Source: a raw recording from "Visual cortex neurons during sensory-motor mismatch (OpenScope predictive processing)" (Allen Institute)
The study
Two-photon calcium imaging of visual cortex in an awake, head-fixed mouse (839909, male, Snap25-IRES2-Cre with an Oi4 jGCaMP8s reporter) through a 72 min session of mismatch, control, zebra and RF mapping blocks.

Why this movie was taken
It is one of three windows of the same field, drawn at random, so it may be uneventful. It comes from the sensory-motor mismatch block, 18.4 min into the session: grating motion is coupled to the running wheel, with rare 0.35 s deviants. Here these are another orientation (orientation_90) at 15.3 and 31.0 s, an omission at 20.1 s and a halt at 23.2 s. The field is in the lateral visual area (VISl), 400 um deep, 0.78 um per pixel. Ribosome-tethered, cell-body-targeted jGCaMP8s in neurons of all classes is shown in grey, brighter with activity. There are 214 frames over 0 to 59.69 s, about 0.28 s apart. Motion- and crosstalk-corrected 10.71 Hz frames were averaged in threes, blurred 2 px and shown at one fixed contrast (gamma 0.7), so brightness is not linear in fluorescence and fast events are smoothed. Running speed is not included.

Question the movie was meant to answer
Does the activity of VISl neurons change around the brief deviants, and if so, in which cells and when, compared with the rest of the minute?

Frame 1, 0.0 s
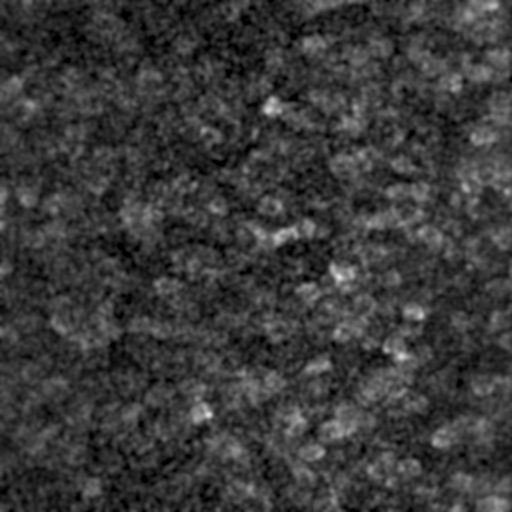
This is a network of cortical neurons in VISl, a higher visual area of an awake mouse, filmed 400 um down, probably around layers 4 to 5. Excitatory and inhibitory cells both carry the sensor, so cell class cannot be read from the signal. When a neuron fires, calcium enters through voltage-gated channels and binds jGCaMP8s, which brightens; pumps and buffers then clear the calcium. Tethering to ribosomes keeps the sensor in the soma, which is why several cells appear as rings around a dark nucleus, with little neuropil glow between them.

VISl receives feedforward input from V1 and the thalamus, plus feedback and locomotion-related signals. Here the mouse's running drives the grating, so its motor commands can predict visual flow. In other work, mainly in V1 layer 2/3, some neurons respond when flow halts unexpectedly. The deviants ask whether these VISl cells signal such mismatches, or simply a new orientation or the loss of a stimulus.

At the start, before any listed deviant in this minute, activity looks sparse: most somata are dim, and a scattered few, some side by side, are brighter. These may be firing, or may just hold more sensor or resting calcium; only change over time will tell.

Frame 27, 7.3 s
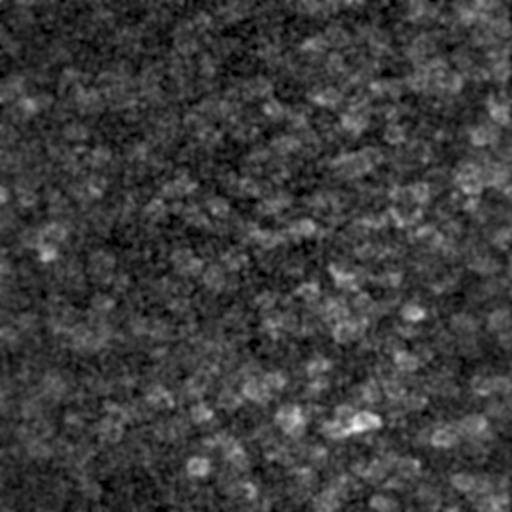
Before any deviant, VISl neurons are already firing in sparse bursts that are not shared across the population. A soma in the lower cluster of touching cells brightens strongly only by 7.3 s, while its neighbours change much less; a ring-shaped cell below and to its side and another on the far side of the field also light up then. Each has probably just fired a few spikes, letting calcium in faster than pumps can remove it.

The earlier question about the bright cells now has a partial answer. One in the upper field was bright at 0 s, dim by 1.1 s, bright again at 2.5 s and then faded, so it was probably active in separate bouts. Another stays bright at nearly every moment, which fits sustained firing or simply more sensor.

With the grating coupled to running, visual drive, locomotion or internal activity could explain these bursts. They set the baseline: a lone cell brightening near a deviant would not by itself show a mismatch response.

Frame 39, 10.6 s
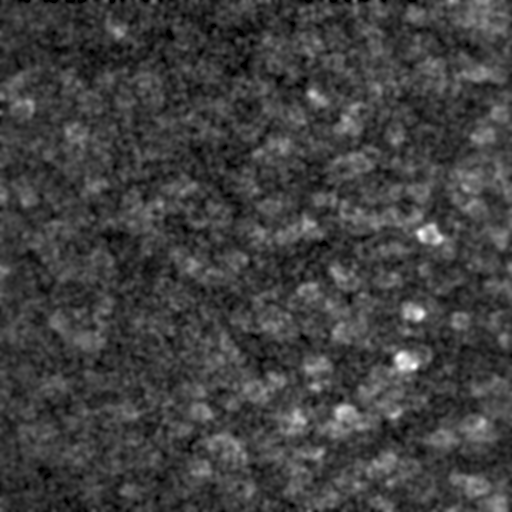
Still almost 5 s before the first deviant, VISl activity passes from one small set of neurons to another. The cell in the lower cluster and the ring-shaped cell near it stay bright to 7.8 s but are dim by 8.4 s, so their spiking probably stopped or slowed and calcium was cleared within about half a second. A neuron near the middle of the lower field then flares at 9.5 s and is much dimmer by 10.1 s, as a brief spike burst would produce.

By 10.6 s two other cells, above and below the persistently bright one, are strongly active; the upper had begun to brighten at 10.1 s. A different member of the lower cluster is now the brighter one, so touching neurons are active at different times. The two late cells could share an input, but one near-coincidence may be chance. The persistent cell hardly changes, still fitting sustained firing or more sensor.

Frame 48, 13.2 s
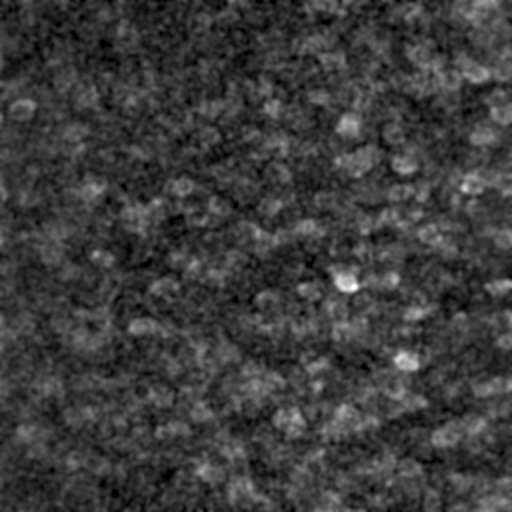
VISl neurons still fire in short bouts of their own, but more of them are active at once than in the first ten seconds: about seven of 67 followed cells between 10.6 and 13.2 s, against two or three before. A shared rise in drive, perhaps from running or arousal, could lift many cells while leaving their individual timing separate. The focus shifts slightly between 10.6 and 11.8 s, which may add to the count.

The two late cells from 10.6 s part ways: the upper stays bright to 11.5 s and then fades, while the lower weakens by 11.2 s and holds a moderate level to 13.2 s. The lower-cluster cell stays strong to 11.2 s, is near rest at 11.5 to 11.8 s, and flares again at 12.1 to 12.3 s, consistent with two separate spike bursts. A small neuron about 100 um away is bright at 11.5 s, when the cluster cell is not, and again with it at 12.3 s, so they are only loosely coupled. Two distant cells flash at 11.8 s and are dim by 12.3 s; a central neuron flares at 13.2 s.

The persistently bright cell is clearly dimmer by 13.2 s, so high sensor content alone cannot explain it; its firing has probably slowed.

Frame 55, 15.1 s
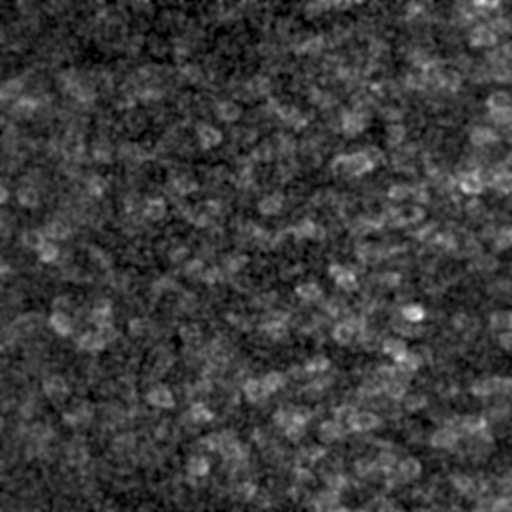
VISl neurons keep handing activity from one to another right up to the first deviant, due about 0.2 s after this frame. The central neuron stays bright to 13.5 s, then fades through 13.7 and 14.0 s, and the lower of the two late cells fades over a similar period. Their gradual decline fits spiking that slows while calcium is pumped out. A neuron toward the far edge of the upper field peaks around 13.7 to 14.0 s and is dim by 14.9 s.

On the opposite side, one soma is brightest at 14.3 to 14.6 s, and a curved group of touching neurons below it becomes modestly brighter from then. That group could share local input, though a slight change in focal depth could also sharpen several cells at once.

The neuron that brightens steadily from 14.0 to 15.1 s, just above the fading lower cell, is the persistently bright one recovering from its dip. Its signal fell to about half its earlier level by 13.7 s and has doubled again by 15.1 s, which fits tonic spiking that paused and resumed. The rise precedes the new orientation, so continued brightness after 15.3 s should not by itself be called a deviant response.

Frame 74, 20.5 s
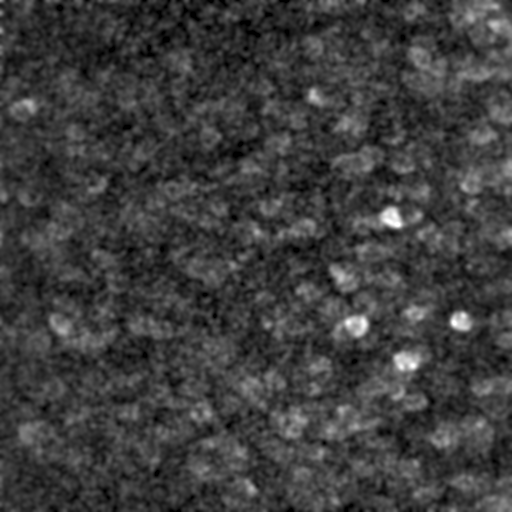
VISl gives no clear population-wide response to the new orientation at 15.3 s, but one small neuron answers it. This normally dark profile lies about 25 um from the cell that peaked at 13.7 to 14.0 s. It has shown no earlier transient, brightens to a maximum at 15.7 s, about 0.4 s after onset, and has mostly faded by 16.0 s. It may prefer the new orientation or signal its unexpectedness. A ring-shaped low-field cell, already modestly bright beforehand, also brightens at 16.0 to 16.3 s and fades by 16.8 s, when a ring-shaped upper cell flares. The persistently bright neuron has dimmed by 15.4 s and recovers from 17.4 s, and a central neuron is intensely bright from 17.4 s to 18.8 s, too late to assign readily to the deviant.

At 20.5 s, 0.4 s after omission onset, three neurons switch on together. All are at or near rest at 19.9 and 20.2 s, so their rise follows the onset of the omission, and the focus is steady, so tissue movement does not explain it. They could signal stimulus loss or mismatch, or even the grating's return, due near 20.45 s. The upper one has been nearly silent until now; the lower one is the late cell that fired before any deviant. A fourth, central neuron was bright from 19.3 s, faded by 20.2 s and is bright again. One omission cannot exclude coincidence or a change in running.

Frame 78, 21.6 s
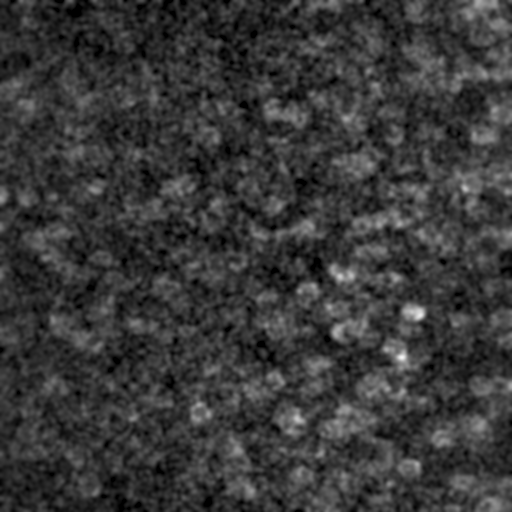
The neurons that switched on at the omission quickly fall quiet, so their activity was a transient rather than a lasting change of state. The omission should have ended near 20.45 s. The upper, outermost and lower cells and the central fourth all weaken at 20.7 s and are near rest by 21.0 s. Their spiking probably stopped within a few tenths of a second, leaving pumps and buffers to clear calcium. The field does not shift or defocus at 21.0 s, so the drop is a real loss of signal.

This brevity fits an omission response, though baseline bursts ended just as fast. Recurrence is stronger evidence: in an earlier minute of this same block, the upper and lower cells again switched on together within about half a second of another omission, while the outermost cell stayed silent. Two omissions are still few, and running could accompany both.

The neuron between the central and outermost cells that brightens from 20.7 s to 21.6 s is the persistently bright one. It had already dimmed by 19.6 s, before the omission, so its recovery need not be a delayed response. Most other somata change little.

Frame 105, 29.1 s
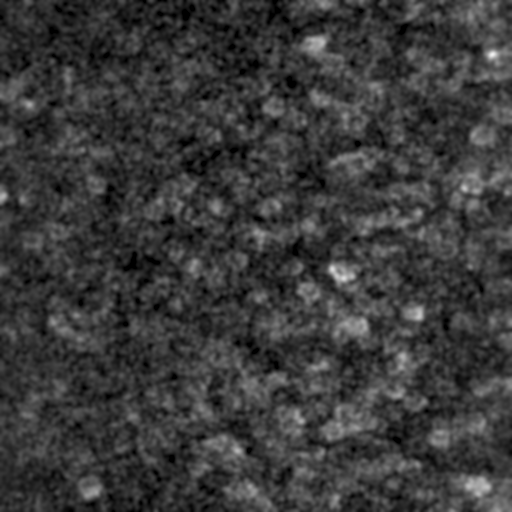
VISl shows no sustained, population-wide response to the halt of visual flow at 23.2 s; its neurons go on firing in separate bouts. A central neuron is active from 22.1 s and intense at 23.0 s, so the halt cannot have started its burst. It weakens by 24.1 s, is dim at 25.2 s, then fires strongly again at 26.6 s with no deviant present, which suggests recurring bursts.

The best halt candidate is a neuron near the top of the field. It is faint at 23.3 s, switches on at 23.5 s, about 0.35 s after halt onset and as flow resumes, and stays bright to 24.7 s before going dim by 25.2 s. The timing fits a response to stopped or returning flow. The same neuron was briefly active near 4 s, however, and is active again around 27.5 and at 29.1 s without a deviant, so chance or a change in running remains plausible. In other work, V1 neurons also respond to sudden stops of gratings not coupled to running (PMC8655498), so even a reliable response here need not be a mismatch signal.

A neuron below the central one peaks at 22.4 s, before the halt, and flares again from 25.2 to 26.1 s, so its second burst is probably unrelated.

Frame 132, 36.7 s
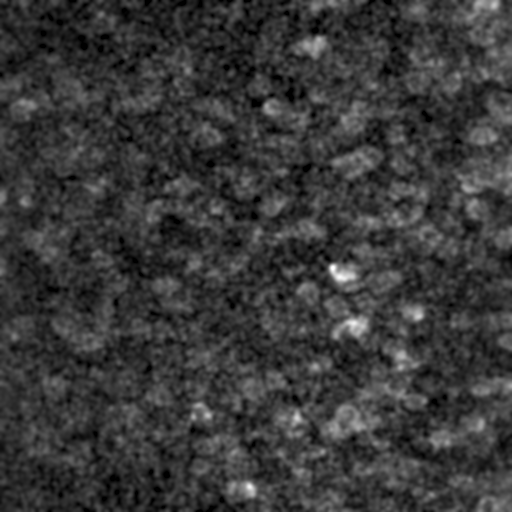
VISl again gives no visible population-wide response to the new orientation at 31.0 s, but the small neuron that answered the first one fires again. It has been dark since 16.0 s, peaks at 31.4 s, about 0.4 s after onset, and is nearly gone by 31.7 s. Two matching transients and no others so far make it the clearest deviant-linked cell of the minute. In other minutes of the session it also brightens at every orientation change, including open-loop ones uncoupled from running, which favours a preference for this orientation over a sensorimotor mismatch signal.

A ring-shaped neuron low in the field appears at 31.7 s, after the deviant should have ended, peaks at 31.9 s and is gone by 32.5 s. It is the cell that brightened at 16.0 s, but it also fired at 7.3 s without a deviant, so its link is weaker.

A central neuron is already weakening by 30.3 s, so the deviant did not start its decline. It is brightest at 34.2 s, weak at 35.3 s and strong again at 36.7 s. The neuron near the top, the earlier halt candidate, also brightens at 34.2 and 36.7 s, further weakening its link to the halt. Shared input or behavioural state could pair these distant cells, but a neuron just below the central one is bright at 33.1 and 36.7 s, not 34.2 s, so focus alone is unlikely to explain everything.

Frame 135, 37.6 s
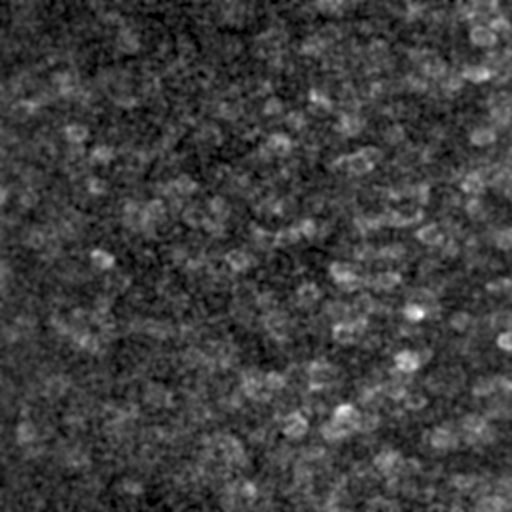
VISl is now about 6 s past the last listed deviant, and its neurons still pass activity from one to another, so this turnover needs no mismatch to drive it. The pair suspected of sharing input separates: the neuron near the top is much dimmer by 37.0 s, while the central one stays intense then and fades through 37.3 to 37.6 s. The cell just below the central one also drops by 37.0 s. These three probably stopped or slowed spiking at different moments, which weakens a lasting shared drive.

A lower-cluster neuron, a dim ring around its nucleus until 37.0 s, flares at 37.3 s and is already weaker by 37.6 s, as a brief spike burst would produce. At 37.6 s the neuron below the persistently bright one, another at the near edge and one on the far side brighten together. Common input is possible, but many resting rings look crisper then, so a slight focal shift may contribute.

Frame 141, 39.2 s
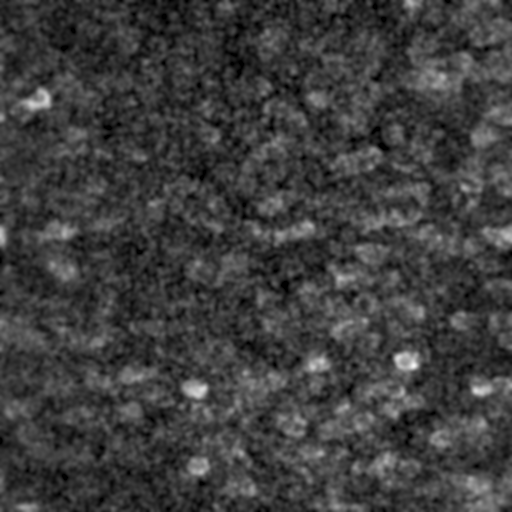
VISl neurons recruit a new active set about 8 s after the last deviant, within a stretch when many cells are already active: about nine of 67 followed cells since 37.6 s, against a usual three. Two neurons in the lower field, one toward its near edge and one in the upper far field go from dim or faint at 39.0 s to bright at 39.2 s, while another low-field cell brightens more modestly. Shared input, running or arousal could recruit them. The tissue also moves in depth here: even structures with steady brightness match their usual pattern least at 39.0 to 39.2 s, so some cells may simply have come into focus. This grouping is therefore a poor comparison for the one at 20.5 s, when the focus was steady.

Before that, the cells that brightened at 37.6 s separate: the far-side and near-edge neurons fade by 38.4 s, while the one below the persistently bright cell stays active throughout. The persistent cell itself is dim by 38.4 s.

A ring-shaped neuron, the upper of the two late cells from 10.6 s, is modest at 37.8 s, intense by 38.1 s and declines over about a second. This quick rise and slower fall fits a spike burst followed by calcium clearance, perhaps with some continuing spikes.

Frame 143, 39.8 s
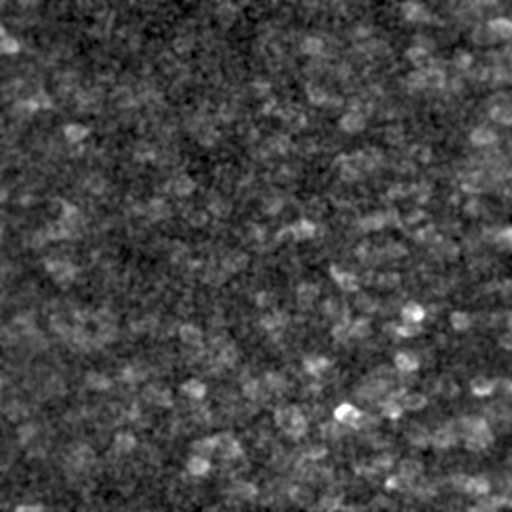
VISl reaches its broadest activity so far at 39.8 s, about 8.5 s after the last deviant ended. About a quarter of the cells rise clearly above rest, against about one in twenty usually, and the tissue between the flaring somata also brightens by about a fifth, partly subsiding in the next frame. A brief network-wide drive, as running or arousal can give, could do this without any listed deviant. The focal displacement that began near 39.0 s is still present, so bringing brighter tissue into view may account for part of it.

The set recruited at 39.2 s is still bright at 39.5 s, but because the displacement also lasts, this does not rule movement out. By 39.8 s the upper far-side neuron has dropped sharply, and the cell below the persistently bright one and another in the lower field have weakened, while others remain active. Any shared input therefore acted on them unequally.

Two neurons flare. One in the crowded lower cluster is barely distinguishable at 39.5 s but among the brightest by 39.8 s, as a fresh spike burst would produce. The other is the persistently bright cell, which doubles its signal after more than a second of dimness, together with a smaller profile touching it. Its tonic firing has probably resumed, although refocusing could add to the change.

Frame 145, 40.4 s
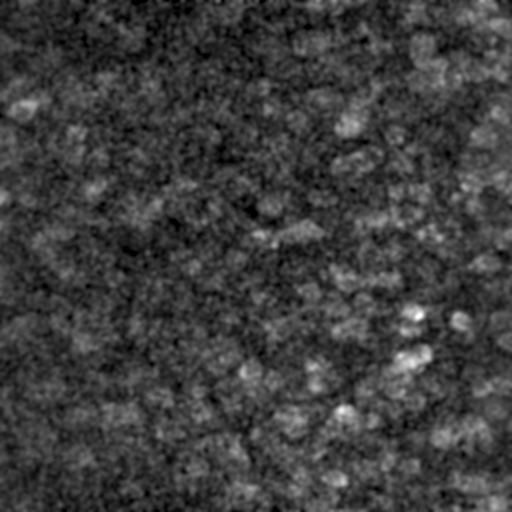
VISl activity falls back from its 39.8 s peak, and the group recruited at 39.2 s has largely dispersed by 40.4 s, more than 9 s after the last deviant, while a few lower-field neurons continue. The flaring lower-cluster neuron stays intense to 40.1 s and is clearly weaker by 40.4 s, as expected if its burst ended and pumps began clearing calcium. The persistently bright cell is at its brightest at 40.1 s and declines more slowly, so it probably kept firing.

The ring-shaped cell below it, fading at 39.8 s, is still moderate at 40.1 s and recovers at 40.4 s, when a neuron touching it becomes bright in the same frame. This could reflect shared local input, but one coincidence cannot separate that from chance, and no order is resolved between them.

The outermost neuron of the omission group, dim at 40.1 s, brightens by 40.4 s with no deviant present. Its firing at 20.5 s therefore cannot be taken as specific to stimulus loss. Local renewed firing of this kind belongs to the baseline.

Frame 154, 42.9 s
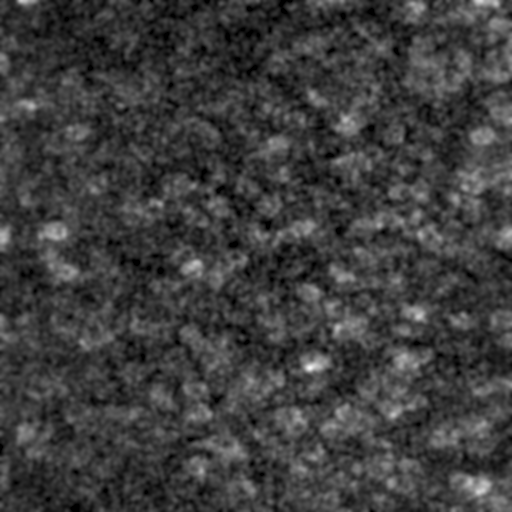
VISl activity first narrows to a few neurons, then spreads to a new scattered set about 11.5 s after the last deviant ended. The neuron touching the ring-shaped cell is dim again by 40.6 s, so it fired only briefly. The ring-shaped cell stays bright through 41.5 s and flares to its peak at 42.0 s without visibly recruiting it again. That renewed rise implies fresh spiking on top of calcium not yet cleared; by 42.9 s the cell has dimmed markedly. The outermost omission neuron peaks at 40.6 s and fades by 41.2 s. The persistently bright cell is dim from 40.9 to 41.5 s and has recovered by 42.6 s, when the ring-shaped cell is already declining.

At 42.9 s a lower-field neuron, faint at 42.6 s, becomes intense, while several far-side somata and one near the field's lower edge also brighten. The focus is close to normal in this frame, so common input or a change in running is a likelier cause than tissue movement, though chance remains possible. About as many cells switch on as at the omission, so a grouped onset by itself is no evidence of mismatch. What still sets the omission apart is that two of its cells fired together at another one.

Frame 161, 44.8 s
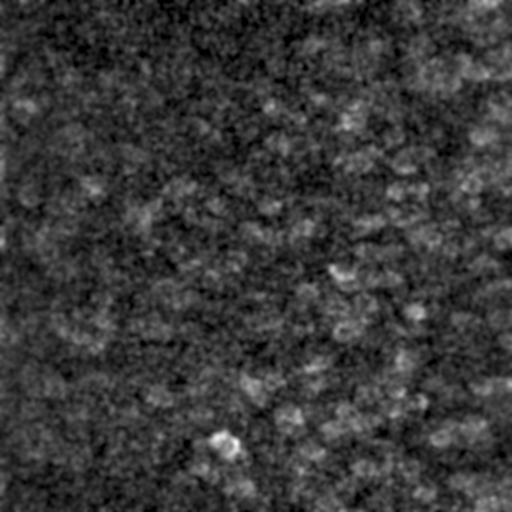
The set of VISl neurons recruited at 42.9 s breaks up within about half a second, and others take over one at a time, more than 13 s after the last deviant ended. One far-side soma brightens further at 43.2 s but is faint by 43.4 s, when another above it peaks. The intense lower-field neuron holds to 43.2 s, then declines unevenly, with a small rebound at 44.3 s that fits a few more spikes during calcium clearance. These different endings suggest that any common input at 42.9 s was brief.

New activity takes several time courses. A lower-field neuron flashes only at 43.4 s, probably a very short burst. A central one brightens by 43.7 s and stays active to 44.8 s. A ring-shaped neuron near the lower edge is modest from 43.7 to 44.3 s, then becomes the brightest cell by 44.8 s, as accumulating calcium from repeated spikes would produce. Slow build-ups as well as flashes therefore belong to the deviant-free baseline.

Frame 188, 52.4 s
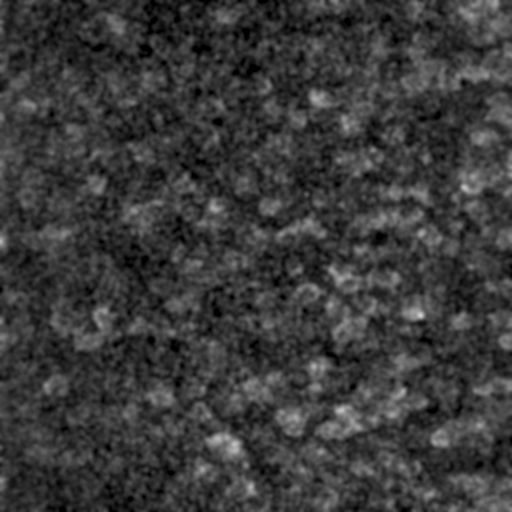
VISl passes through its quietest stretch of the minute between about 46 and 51 s, roughly 15 to 20 s after the last deviant ended. On average only about one of 67 followed cells is clearly active, against a usual three, and the field as a whole is among its dimmest. A drop in running or arousal could withdraw drive from many cells at once, but neither was recorded here. The ring-shaped neuron near the lower edge has lost most of its signal by 46.0 s, so its slow build-up ended in a burst that did not last.

Even then, single neurons fire. A lower-cluster neuron and a small nearby profile are bright together at 47.4 s but not at 48.8 s; shared input or chance could pair them. The central neuron weakens by 47.4 to 48.8 s, recovers from 49.0 s, is intense at 49.9 s and has faded by 52.4 s. Such recurrence without a deviant resembles its repeated bursts around the halt.

Activity then picks up modestly. Between 51.3 and 52.1 s a neuron near the lower edge, a lower-cluster cell and one in the curved far-side group each flare for less than about a second, and by 52.4 s most are fading. The quiet was therefore a lull of about five seconds, not a lasting shutdown.

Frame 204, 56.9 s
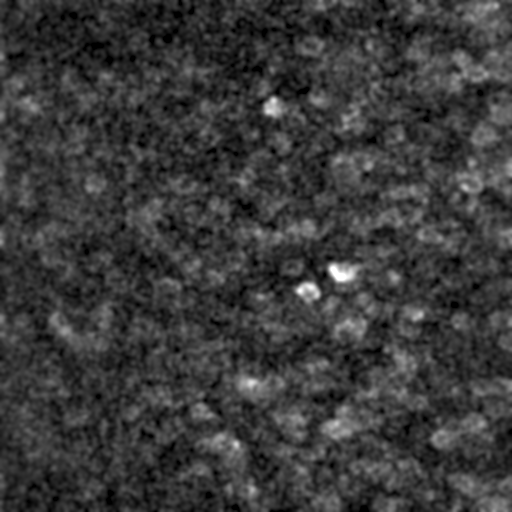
VISl fires in a short flurry until about 53 s, turns fairly quiet, and then a few neurons fire strongly about 25 s after the last deviant ended. An upper neuron is bright at 52.7 s, and a lower-field neuron and two at the near edge are bright at 53.0 s. A near-side neuron in the upper field then peaks at 53.8 s and has faded by 54.6 s.

A central neuron, only modest at 54.6 s, is intense from 54.9 to 55.5 s, close to resting brightness from 55.8 to 56.6 s and intense again at 56.9 s. This fits two spike bursts, with most of the calcium cleared between them within about 0.3 s. A nearby ring-shaped neuron stays dim through the first burst but is bright at 56.9 s, so the two are not tightly coupled. Its resting ring was already visible, so its brightening probably reflects calcium entry rather than a focal shift.

An upper neuron and, more modestly, a lower-field one also switch on between 56.6 and 56.9 s, when the focus changes only slightly. Shared input or running could recruit this set, but so could chance. It is another near-simultaneous onset without a deviant, and shows that a group as tight as the one at the omission can arise spontaneously.

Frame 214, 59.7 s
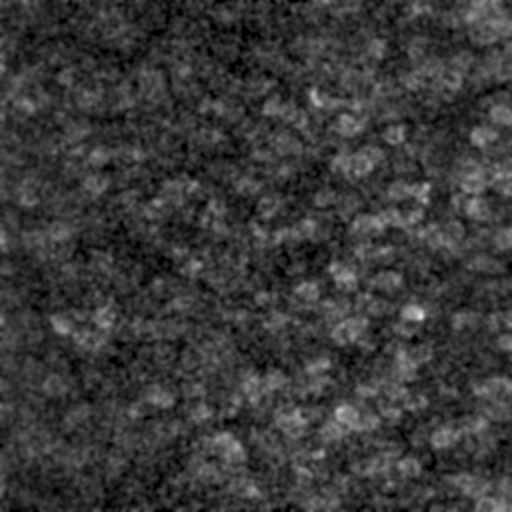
The set of VISl neurons active at 56.9 s breaks up cell by cell, and the minute ends in sparse activity 28 s after the last deviant. The ring-shaped neuron fades by 57.4 to 57.7 s, while the central and upper ones stay bright to 57.7 s, so any common input did not hold them together. A neuron in the curved group on the opposite side builds up to 57.7 s, weakens briefly at 58.3 s and reaches its highest levels at 58.6 and 59.1 s, probably by repeated spiking. The central cell is still low at 58.6 s and recovers only by 58.8 s, so the two do not dip in step and focus alone is unlikely to link them. Both are much weaker by 59.7 s. The neuron that brightens from 58.3 s and stays active to the end is the persistently bright cell, back at its usual level after a dip.

Across the minute, no listed deviant clearly changes the whole population. One small neuron fires only at the two orientation changes, and two of the three omission neurons fire at another omission in a different minute. Similar groupings also arise without deviants, so many repeats aligned to running would be needed to show that any cell signals mismatch.

